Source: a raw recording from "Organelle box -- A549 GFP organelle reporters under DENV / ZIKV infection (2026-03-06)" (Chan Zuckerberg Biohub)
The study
Live A549 human lung adenocarcinoma cells, each well carrying one GFP-tagged organelle marker, were imaged in 3D every 6 h on a spinning-disk confocal under four conditions: two uninfected replicate wells, Dengue-virus-infected and Zika-virus-infected. The collection allows organelle markers and label-free cell appearance to be compared across these conditions over time.

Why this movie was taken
It is one field of an uninfected control well (B5), one of 18 uninfected fields with this marker; no virus was added. Left panel: GFP-tagged ATP1B3, a plasma membrane marker, as a maximum projection that may not span the whole cell depth, shown with gamma 0.7 and fixed contrast; the brightest parts can saturate. Right panel: label-free phase of the same field, one plane, reconstructed from brightfield. Scale 0.353 µm per pixel. There are only 4 frames, at 0, 6, 12 and 18 h after the first frame, so cells can move, divide or detach unseen between frames. No correction for bleaching, drift or focus was added. Fields of one well may overlap and are not independent replicates. The field was not chosen for what it shows and may be uneventful.

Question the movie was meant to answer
In uninfected cells, what do the ATP1B3-GFP signal and the cells' number, shape and arrangement look like over 18 h, and does anything change, as a baseline for the infected wells?

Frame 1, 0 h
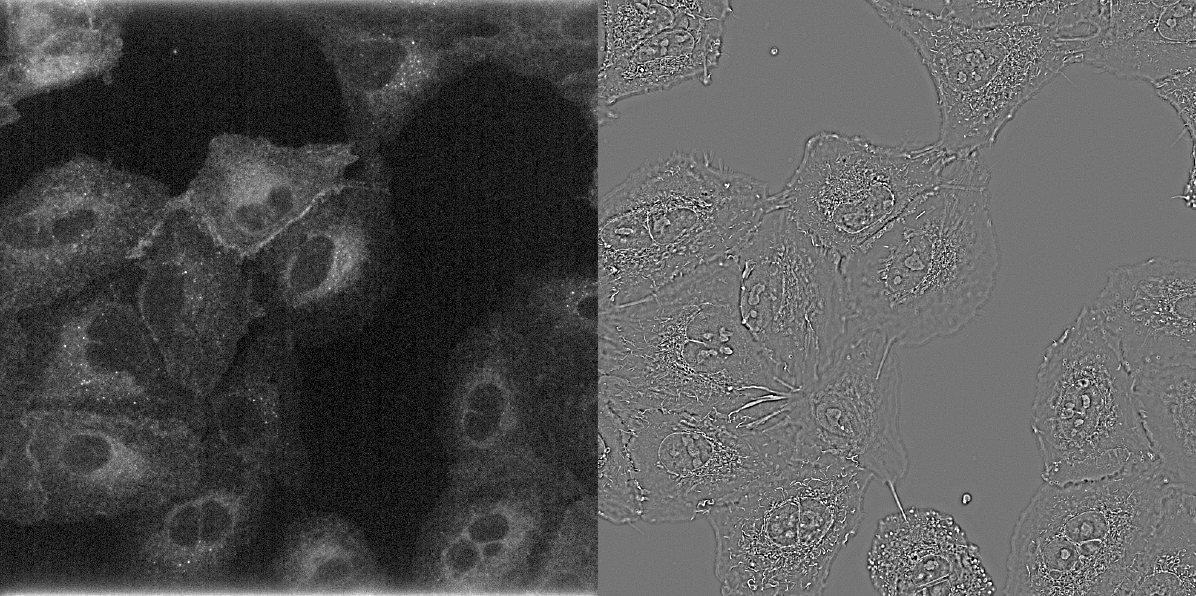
These A549 lung adenocarcinoma cells keep their sodium and potassium gradients with the Na,K-ATPase, and ATP1B3 is one of its β subunits. From other work, β subunits pair with the catalytic α subunit in the endoplasmic reticulum, help it fold and accompany it through the Golgi to the plasma membrane; β subunits can also contribute to cell adhesion. The marker therefore reports the cell surface plus whatever protein is being made or recycled inside. With no virus added, this well probes how much cell number, shape and marker distribution drift on their own over 18 h.

At the start, the cells are well spread and attached, forming loose islands with open substrate still available for growth or migration. ATP1B3 lines some cell contacts, most clearly around one strongly expressing cell, although steep or overlapping membranes also look brighter in projection. It also fills a perinuclear zone, probably ER and Golgi, and marks scattered puncta that could be endosomes or lysosomes. Nuclei exclude it, and several cells show two or more nuclear profiles, suggesting binucleate or lobed nuclei. Expression differs between neighbours. Phase shows prominent nucleoli, granular perinuclear cytoplasm and thin free edges; one more compact, granular cell has a fine process reaching a neighbour. No cell is clearly in mitosis.

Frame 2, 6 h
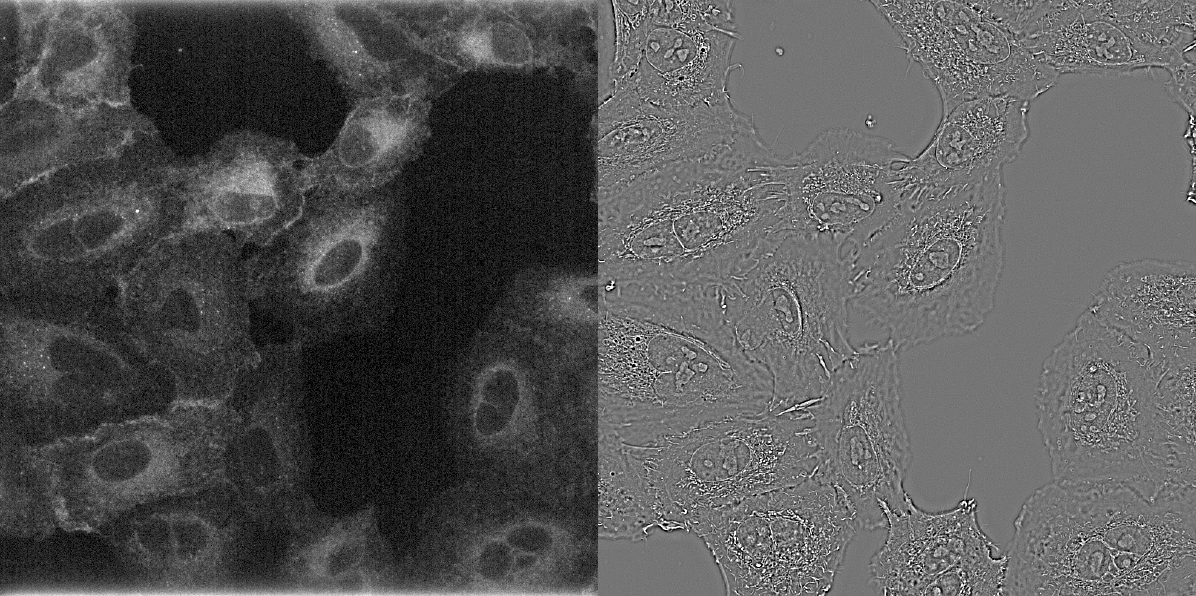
The cells are rearranging and closing part of the open substrate, as motile, growing epithelial cells would. On the left, a cell now occupies space that was bare, probably having crawled in from outside the field, and ATP1B3 lines its border with the binucleate neighbour. A smaller cell now sits where the central and upper islands barely touched. It and the former strongly expressing cell, now with one evident nucleus, share similarly strong perinuclear ATP1B3. They could be daughters of an unseen division, but another strongly positive cell has also appeared in the upper island, so bright cells can arrive by migration and brightness is weak evidence of kinship. The compact granular cell has flattened and become angular, with spiky edges, and still shows its two nuclei.

ATP1B3's long bright border around the strong cell is now shorter and broken, while contacts of the lower-left cell have become more sharply lined, so contacts are being remodelled rather than simply lost. ATP1B3 still outlines many nuclei, as it already did at 0 h, which supports an ER pool because the nuclear envelope is continuous with ER. Bright ATP1B3 puncta are clearly fewer than at 0 h; endosomal or lysosomal cargo may have been cleared or moved, but nothing here identifies the compartment. Multiple nuclear profiles persist in several cells, arguing against brief late mitosis there.

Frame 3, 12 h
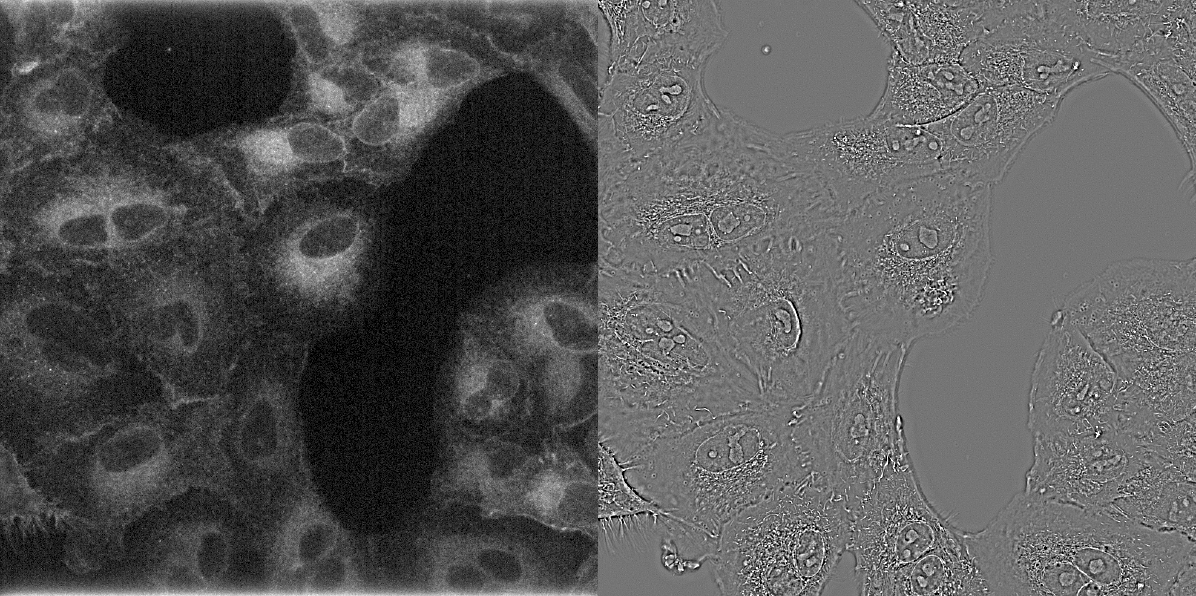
The islands are joining into a more continuous sheet, and bare substrate is down to about 19% of the field from 27% at the start. Cells from the upper island have packed against the two strongly ATP1B3-positive cells, and spreading at the bottom turns a near-touch between the left and right groups into a broad link, leaving open substrate with smoother, curved borders. Tension along connected cell edges could smooth them, though this is a guess. At the lower left, a sharply outlined cell borders bare substrate with a comb of fine spikes, probably retraction fibres or filopodia.

In the right island, smaller, brighter cells occupy the area of the large cell with two nuclear profiles. The upper one still shows two profiles, so it may be the same cell, compressed as neighbours moved in; an unseen division also remains possible. No mitotic figure is visible.

In the cell facing the gap, the ATP1B3 pool has changed side. It was heaviest toward the gap at 0 h, formed an uneven ring at 6 h and now lies mostly below the nucleus. Fine phase granules share this zone, but the most conspicuous vesicle cluster lies beyond it and carries little ATP1B3, so those vesicles are not the main store; ER or Golgi is the likelier one. The two strong cells hold their pools on opposite, outward-facing sides, which does not establish kinship. Many contacts remain weakly lined, so perinuclear signal still dominates. The paired nuclei in the left cell persist, supporting stable binucleation.

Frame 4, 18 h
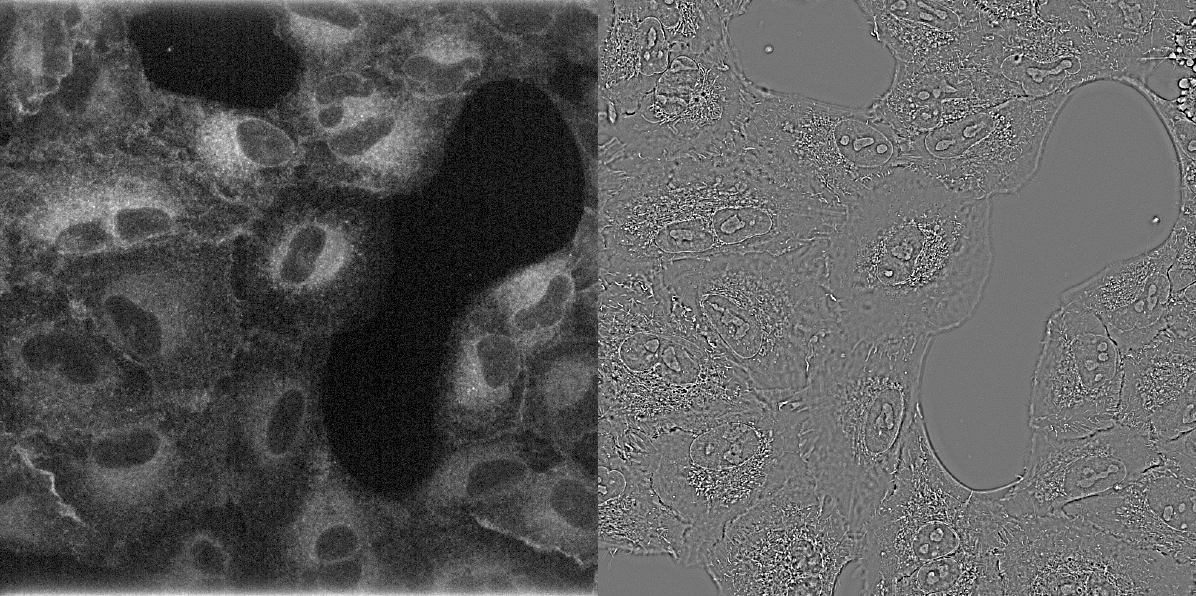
The A549 cells are still spreading into a sheet. The main opening, which reached the field edge at 12 h, is now enclosed, as cells advance from the right and below; its visible area fell from about 6,200 to 4,600 µm². The upper opening has also shrunk, and bare substrate is now about 14% of the field. Spreading and migration explain this without requiring division, and no mitosis is visible.

In the gap-facing cell, ATP1B3 now flanks a reoriented nucleus on both sides, more heavily toward the gap, with granules redistributed to match. The pool has lain in a different direction in each frame, so this is not lasting polarization; these organelles probably shift with nuclear position and cell shape. An upper-island cell beside the strong cells shows a small extra nuclear profile about 8 µm across containing nucleolus-like bodies, which fits a nuclear lobe or second nucleus better than a micronucleus. The left binucleate pair persists.

ATP1B3 brightens a contact at lower left, perhaps through accumulation or steep membrane overlap, while the one at lower right stays as bright as at 12 h; perinuclear signal still dominates and has strengthened in the left binucleate cell and the right island. A refractile cluster at the upper-right margin could be blebbing or debris. Thus, uninfected cells already vary in crowding, nuclear form and marker position, which infected-well comparisons must allow for.

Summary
A549 cells balance spreading and migration with adhesion to neighbours, while the Na,K-ATPase maintains their ion gradients. ATP1B3 is a β subunit that, from other work, matures with the α subunit through ER and Golgi to the surface (PMC8192048). At 0 h the cells formed loose islands, with ATP1B3 lining some contacts, filling perinuclear zones, outlining many nuclei and marking puncta. By 6 h cells had entered bare substrate, the strong contact line had shortened while others sharpened, and bright puncta had become scarcer. By 12 h the islands were broadly joined at the bottom, the open edges had become smoothly curved and the gap-facing cell's pool had changed side. By 18 h the main opening was enclosed and smaller, and that pool flanked the nucleus on both sides. Bare substrate fell from about 27% to 14% of the field. Migration and spreading can explain the closure. Division may have contributed, but no mitosis was caught in four snapshots, so its share is unknown. The left binucleate cell stayed interphase-like throughout.

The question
The movie answers partly. ATP1B3-GFP is strongest around nuclei in all four frames, with patchy contact lines that move, fade or brighten (0, 6 and 18 h). Mean signal over cells rose by about half from 0 to 18 h, but three other uninfected fields changed by only about −3 to +26%, so the rise is not a uniform baseline; expression, cell thickness, focus and arriving bright cells could each contribute. Bright puncta dropped sharply after 0 h here and in those fields, and also in one Dengue-well field, so their loss is not specific to infection. The cells stay mostly flat and attached, become more crowded and close much of the open substrate (compare 0 with 18 h), as in the other uninfected fields, where bare area fell from 25–31% to 4–14%. Their number appears to rise, from roughly 16 to 22 by eye, but immigration and division cannot be separated at 6 h spacing. No widespread rounding or loss occurs. A few fields cannot define normal variation; the remaining uninfected fields are needed.

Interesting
1. Paired or multiple nuclear profiles recur. The left pair persists from 0 to 18 h, as does a pair in the initially compact bottom cell. This could reflect failed cytokinesis or fusion; I am fairly confident of binucleation in the left cell, less so elsewhere. Membrane and DNA labels with imaging every 10 minutes would show its origin and whether these cells divide.

2. Much ATP1B3 is perinuclear, and in the gap-facing cell the pool's heaviest side differs in every frame, while the largest vesicle cluster at 12 h lies outside it. In other work, unassembled β subunits are held in the ER (PMC8192048), so tagged subunits may exceed available α subunit; Golgi is another possible site, and surface membrane over the thick cell centre adds signal. Internal retention is likely; its cause is a guess. Organelle co-staining, surface labelling of non-permeabilized cells, and α1 co-expression would test this.

3. Gap borders become smooth, concave arcs at 12 and 18 h, suggesting tension shared across neighbours, perhaps through an actomyosin cable; in other epithelia, concave edges favour such purse-string movement and convex edges favour crawling (PMC12527913). Confidence is low, because adhesion and spreading could also shape them. Actin and myosin imaging, laser cuts and myosin inhibition would distinguish these.

